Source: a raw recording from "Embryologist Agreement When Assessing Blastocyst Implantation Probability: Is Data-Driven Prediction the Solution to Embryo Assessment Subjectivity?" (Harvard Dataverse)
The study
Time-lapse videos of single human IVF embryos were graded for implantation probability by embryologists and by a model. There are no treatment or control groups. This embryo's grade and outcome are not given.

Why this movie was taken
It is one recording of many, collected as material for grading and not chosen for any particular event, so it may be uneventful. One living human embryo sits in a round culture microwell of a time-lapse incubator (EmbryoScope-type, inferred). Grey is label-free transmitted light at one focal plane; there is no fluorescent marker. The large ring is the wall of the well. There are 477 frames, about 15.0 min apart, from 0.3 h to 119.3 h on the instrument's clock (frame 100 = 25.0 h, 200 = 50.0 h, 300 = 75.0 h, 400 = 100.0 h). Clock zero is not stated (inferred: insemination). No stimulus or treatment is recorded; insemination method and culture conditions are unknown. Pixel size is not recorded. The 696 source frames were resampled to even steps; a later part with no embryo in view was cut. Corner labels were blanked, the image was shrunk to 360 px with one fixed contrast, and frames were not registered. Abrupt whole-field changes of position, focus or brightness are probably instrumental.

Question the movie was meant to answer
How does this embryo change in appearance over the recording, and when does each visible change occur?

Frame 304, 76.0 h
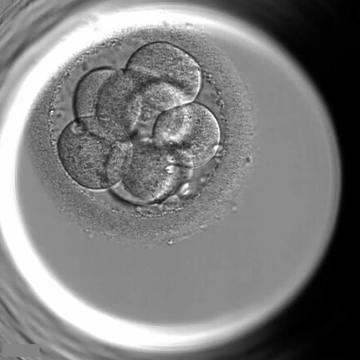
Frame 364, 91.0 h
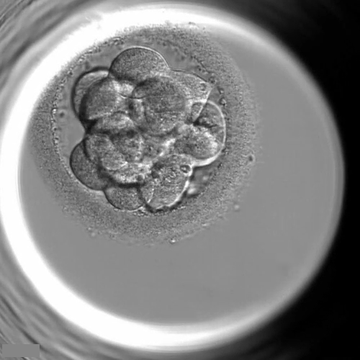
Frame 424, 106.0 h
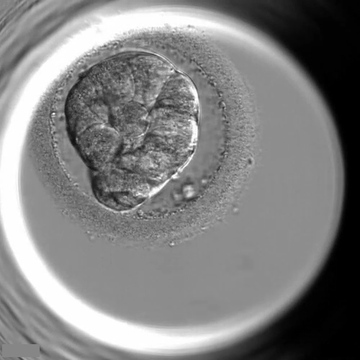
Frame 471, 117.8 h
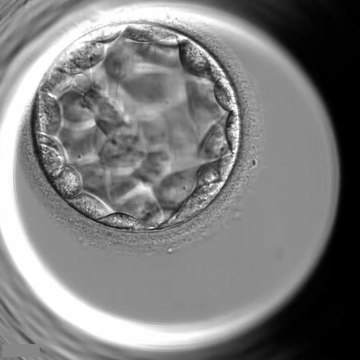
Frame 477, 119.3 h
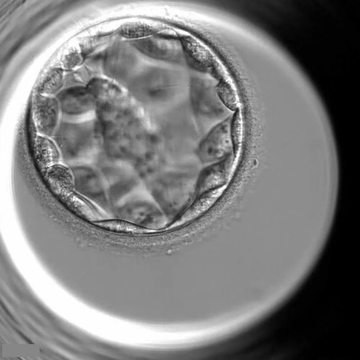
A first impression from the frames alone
First cavity opens centrally in a rosette of wedge cells, with no inner cell visible. Seen: at 98.8 h wedge-shaped cells meet around a central star-shaped cleft. By 102.3 h one layer of cells surrounds the cavity, and each cell in the plane seems to reach the outer surface. No cluster of enclosed cells can be identified. Known: mouse blastocoel fluid usually ends in one eccentric cavity beside an already internal cell group. Inference: this embryo may have cavitated with very few inner cells, using a radial lumen-forming arrangement, and some inner cells could have been added later. Inner cells above or below this plane are an equally open explanation.

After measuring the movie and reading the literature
Embryo cavity looks central in one plane
In one human embryo the first fluid cavity opened, in the single plane filmed, in the middle of a ring of wedge-shaped cells with no definite inner cell group, and cells inside the cavity were seen only after it collapsed during the next round of divisions; a hidden group above or below the plane, or a view along the embryo's axis, could give the same picture.

What would decide this finding, other focal planes or a lineage label, is not available. The substitute test failed: the inner mass plainly visible at 119.3 h is as smooth in fine texture as the cavity centre at 102.8 h, so a group of cells out of the plane cannot be excluded. With one plane, viewing direction alone could make an ordinary eccentric cavity look central.

What is seen is still clear. After compaction, small clefts appear near the embryo's centre at about 95.5-96 h, wedge-shaped cells come to meet at a star-shaped cleft, and by 99.5-102.8 h one open cavity is bordered by about 8-9 cells. The hand-traced cavity lies 0.09-0.18 embryo radii from the centre and meets every radial direction in 4 of 4 frames. Three other embryos gave 0.34-0.61 and 29-43% of directions, with a solid cell mass opposite. Under jittered outlines the two later frames overlap slightly with the least eccentric comparison frames, while the two size-matched frames do not. So this is 1 of 4 embryos, traced by one unblinded observer.

The sequence offers a biological reading. About eight large cells were present until 84 h, a division wave and compaction followed, and no in-plane division was recognised while the cavity opened. By inference the embryo was near the 16-cell stage. Cells then rounded, the cavity collapsed at 103.5-105 h, one round cell lay within it in projection at about 104 h, and cells in the lumen and a granular mass followed. This fits early cavitation with few inner cells and addition of more at the next division wave. I give it about 45%, against 40% for an ordinary inner group outside the plane. No internalising division was traced, and the contents turned at the very moment new cells appeared. One of about nine ring cells may also have been covered by an outer cell, so the first reader's 'each cell reaches the surface' is uncertain by one.

The nearest paper opened shows that human inner cells arise variably around compaction, before the cavity. A light-sheet study saw a single outer cell send a daughter inward in a much later blastocyst and found such moves rare, which speaks against addition as a common route. Reviews place internalisation before the cavity. The record says nothing on this point, and the source paper could not be read. What is left is one embryo with an unusual early cavity in one plane; mechanism and inner cell origin are untested.

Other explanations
1. Viewing direction (about 40%): an ordinary inner cell group lay above or below the plane, so an eccentric cavity seen along the embryo's axis looks central. For: one plane only; texture test fails to exclude it; contents visibly turn at 412-416 just before new cells appear. Against: thin polygonal outlines that look like a cavity floor and no granular blob by eye at 402-411; weak cell-number budget.
2. The capped top cell was already one inner cell in the plane (about 30%; compatible with the best explanation or rival 1). For: crescent and sharp line. Against: the line ends at both neighbour junctions, as in one tilted cell.
3. No inner cell mass at all (below 5%). Against: granular mass at 450-477, though unstained.
4. Focus, stage or decoding artefact (below 3%). Against: stable background, gradual growth.

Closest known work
Nearest, opened: PMC8514238. Human embryos around compaction: inner cells vary in number and size, 37% of human embryos (N = 21 in the passage) had inner cells with fewer than eight outer polarised cells, and one blastomere became internal during compaction. Same: variable inner cell allocation in human. Differs: allocation there comes BEFORE cavitation. Left as new: one label-free case of a first cavity that looks central with few inner cells visible in the plane; the order 'cavity first, most inner cells later' stays a hypothesis.
PMC7618924 (passages): one human blastocyst with one outer cell whose daughter went inside, at 6.25 days; otherwise such moves were rare and divisions mostly tangential. Same: an inner cell added after cavitation. Differs: later stage; speaks against frequent addition.
PMC5964649 (passages): rabbit, asymmetric division wave between 32 and 64 cells needed for the inner cell mass, inner cells already present earlier. Differs: species, stage.
PMC9167809, PMC9860129 (reviews, passages): internalisation about the fifth cleavage; in the second, cavity from the late 32-cell stage by merging microlumens, not yet fully assessed in human.
PMC6993169 (passages): human blastocyst collapse and pregnancy outcome; not early cavity geometry.
Corujo-Simon 2024 Dev Cell: not opened, seen only as a citation; polar trophectoderm internalisation.

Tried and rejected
Automatic cavity segmentation by texture failed in all movies, replaced by hand outlines with a jitter test. Texture test for a hidden inner mass: not discriminating. Exact cell count: prevented by overlap. Focus or stage jump: rejected. Early-cleft panel for ISUK_670 was made but not displayed, so it is not used. Searches for early cavitation and blastocysts lacking an inner mass gave no direct report; only open PMC titles and abstracts are searched, so this is weak evidence of absence.

